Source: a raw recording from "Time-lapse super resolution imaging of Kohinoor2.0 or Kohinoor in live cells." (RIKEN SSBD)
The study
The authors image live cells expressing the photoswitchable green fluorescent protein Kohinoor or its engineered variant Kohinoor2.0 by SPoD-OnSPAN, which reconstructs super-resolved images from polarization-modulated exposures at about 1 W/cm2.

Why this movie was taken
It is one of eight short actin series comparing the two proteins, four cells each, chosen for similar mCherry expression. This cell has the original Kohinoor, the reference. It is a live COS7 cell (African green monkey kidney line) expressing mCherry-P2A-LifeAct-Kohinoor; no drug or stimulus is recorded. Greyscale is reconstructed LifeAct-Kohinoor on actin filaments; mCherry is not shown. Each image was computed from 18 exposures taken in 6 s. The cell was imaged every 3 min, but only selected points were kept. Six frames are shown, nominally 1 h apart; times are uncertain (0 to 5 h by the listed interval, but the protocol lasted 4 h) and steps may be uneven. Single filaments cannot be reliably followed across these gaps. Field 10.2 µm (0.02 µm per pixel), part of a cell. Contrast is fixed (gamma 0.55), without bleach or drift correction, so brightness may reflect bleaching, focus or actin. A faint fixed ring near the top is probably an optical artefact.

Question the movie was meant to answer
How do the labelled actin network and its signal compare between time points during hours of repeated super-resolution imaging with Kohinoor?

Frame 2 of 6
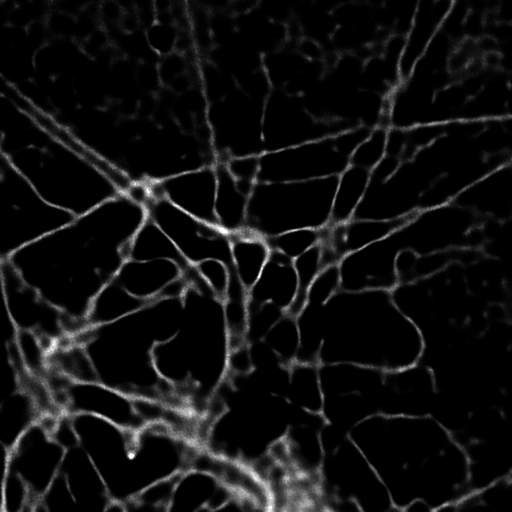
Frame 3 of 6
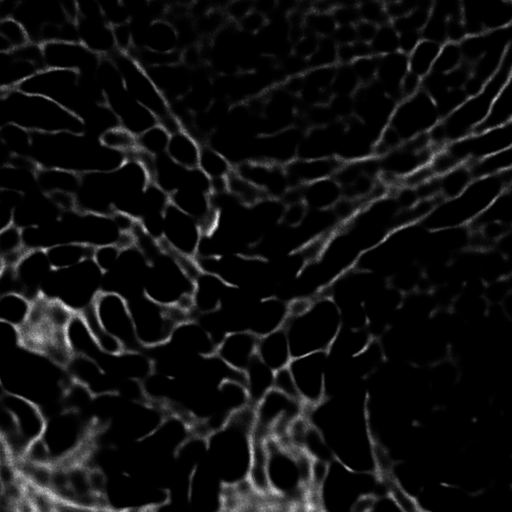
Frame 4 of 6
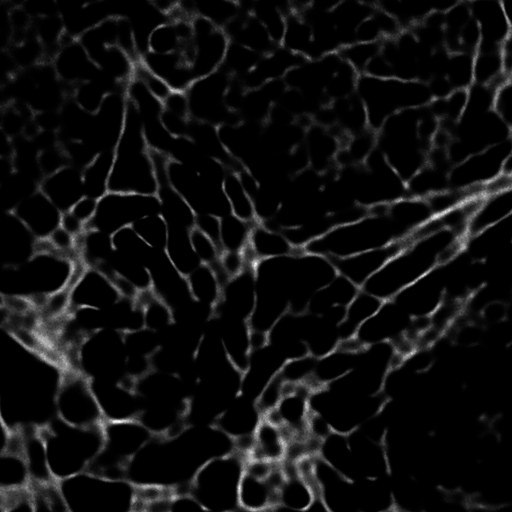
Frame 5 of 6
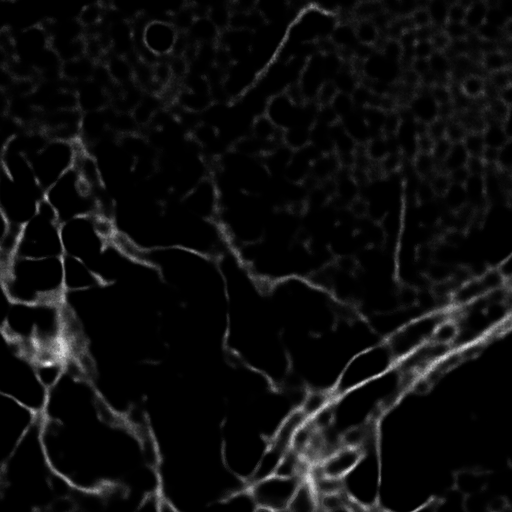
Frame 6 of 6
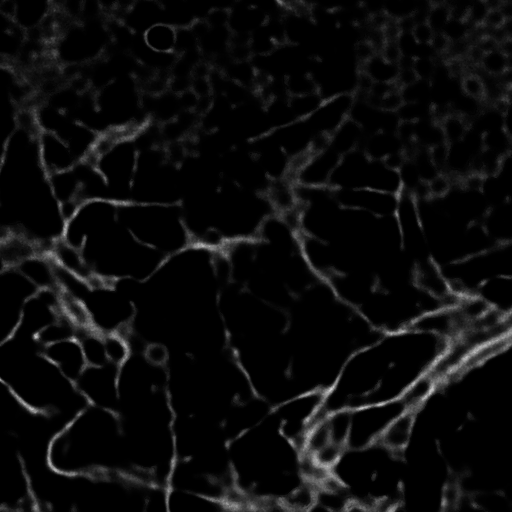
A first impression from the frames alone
The bundle zone steps toward the lower patch while keeping its direction, possibly by recruiting pre-existing frayed strands. Seen: the bundle system lies progressively lower from frame 3 to frame 5 and stays there in frame 6. A hazy frayed strip in frame 4 lies along part of the path where firm bundles run in frame 5. Inference: the cell may move the load-bearing line by thickening a parallel weak strip while dissolving the old bundle, rather than by sliding one bundle. Hazy strips would then be bundle precursors, and the hazy hub of frame 6 a candidate for the next one. Hour-scale gaps cannot decide between this and lateral sliding.

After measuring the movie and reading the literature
Actin bundle zone steps sideways, direction kept
In one of six filmed cells, a band of parallel actin bundles lay about 3 micrometres further to one side over several hours while keeping its direction, but images roughly an hour apart cannot show whether it slid, was rebuilt, or grew partly from a faint strip seen just before.

What decides between the explanations is missing: 3 min frames, myosin or adhesion labels, and photobleached marks. The mechanism is therefore untested, and only the displacement is established, in 1 of 6 cells opened.

That displacement is clear. In this COS7 cell a set of parallel actin bundles lies about 1.2 um, then 2.0 um, then 0.2 um lower from frame 3 to 6, its direction staying at 32-35 degrees. The left hub moves about 4 px during both main steps while the bundle block moves 52 and 92 px, so the field as a whole did not drift; the hub is not steady at other steps.

The hazy strip is real too. Its footprint is empty in frame 3, holds loose actin in frame 4 and more signal in frame 5, when the field is dimmer. In its favour as a precursor, it covers 40% of the frame-5 zone signal within its x range, and one Kohinoor2.0 cell shows a hazy arc firming nearly in place. Against, it is tilted 7-12 degrees, the firm lower strand stands 0.3-0.5 um outside it, and its overlap is only marginally above random (p=0.053). Across six movies, 3 of 41 hazy patch-events firmed in place, two being that same arc; the detector missed the strip itself, so the count is indirect.

Sliding remains open. The shifted bundle matches the next frame better than 97% of searches in unrelated frames at both steps, but similar parallel bundles would do so as well, and the 4-to-5 match is weak (0.37). In-place persistence is not supported at either main step: frame-4 and frame-5 bundles lie on earlier actin no more than many shifted controls, whereas frame 6 does, at almost all thresholds. I lean towards mixed turnover, about 50%, with sliding 27% and relay 18%. These are judgements, not measured frequencies.

Excerpting matters most. Sampling about hourly, at uncertain times, turns continuous movement, replacement or unrelated bundles into the same 'step'. Averaging over 6 s is too short to produce it. Focus change could alter which strands are seen, and reconstruction could give dim actin a frayed texture.

Lateral fusion of moving arcs and loss of slack fibres are described in PMC4714978, and transient or stabilised bundles from cortical meshwork in PMC7877910. The source paper compares only signal quality and duration. What is left is one more example, without a mechanism. 'Load-bearing' is unsupported, and the frame-6 hub cannot be tested because the movie ends there.

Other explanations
1. Lateral sliding of one bundle set, about 27%, raised after a new test. For: best shifted match 0.51 (3 to 4) and 0.37 (4 to 5) exceeds all but 3 of 100 searches of unrelated frames each time (25 frames with flips, so not independent); angle constant. Against: any parallel bundles at the same angle would match, and 0.37 is weak beside the real persistence match of 0.63 (5 to 6).
2. Relay by recruiting the frayed strip, about 18% as main mechanism. For: strip site rises 0.0515 to 0.0772 while the field dims, coherence 0.62 to 0.69; overlap with frame-5 bundles 0.169 against 0.025 at random places (p=0.053, ignores clustering); a hazy arc in Kohinoor2.0 cell 1 firms nearly in place, box coherence 0.52 to 0.75. Against: strip runs 7-12 deg off the bundles; the firm lower strand lies outside it; nothing visible filled the strip's kind of role before frame 4; only 3 of 41 hazy patch-events firm in place. Measured strips lost from their sites: Kohinoor cell 4 0.0501 to 0.0006 (field also falls 0.0061 to 0.0023), Kohinoor2.0 cell 4 0.115 to 0.021 with steady field; a moved strip would read the same.
3. Drift, focus or reconstruction as the whole cause, about 5%. The left hub is steady for both main steps. A focus change could alter which strands appear (honeycomb stronger in frames 5-6), and reconstruction can give dim dense actin a frayed texture.

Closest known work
Nearest: PMC4714978 (opened, passages): in U2OS cells arc precursors fuse laterally during centripetal flow into thick bundles, and non-contractile fibres are disassembled by ADF/cofilin. Same: strands move sideways, thicken, others vanish. Differs: continuous imaging with identified arcs and adhesions. Left as new: only a single COS7 example, at hour gaps, of a zone displaced at constant direction.
PMC7877910 (opened, passages): stress fibres form de novo from cortical meshwork under myosin pulses; many bundles collapse back. Matches a hazy strip that may firm or vanish; differs in imaging myosin and adhesions. Mentions stress-fibre splitting (Young and Higgs 2018, not opened).
PMC3396643 (opened, passages): arcs move inward, thickening, after blebbistatin washout; drug recovery.
PMC8350982 (opened): source, no such analysis.
PMC5316839 (abstract only): vortices, stars, asters in HeLa cortex. PMC8610420 (abstract only): treadmilling stress fibres in Drosophila.

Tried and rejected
Whole-field registration failed on a library argument, replaced by block matching. A strip script failed on an empty mask, fixed in a check. Drift rejected as whole cause for 3-4 and 4-5. The random-placement test (p=0.053) treats the field as uniform and is not strong evidence. The automatic hazy-patch test missed the strip in question and selects low order, so later order rises partly by regression to the mean; it is kept only as a rough count. My first estimate for sliding (17%) was too low given the shift-search control in a check. Literature searches found no closer case: weak evidence of absence.

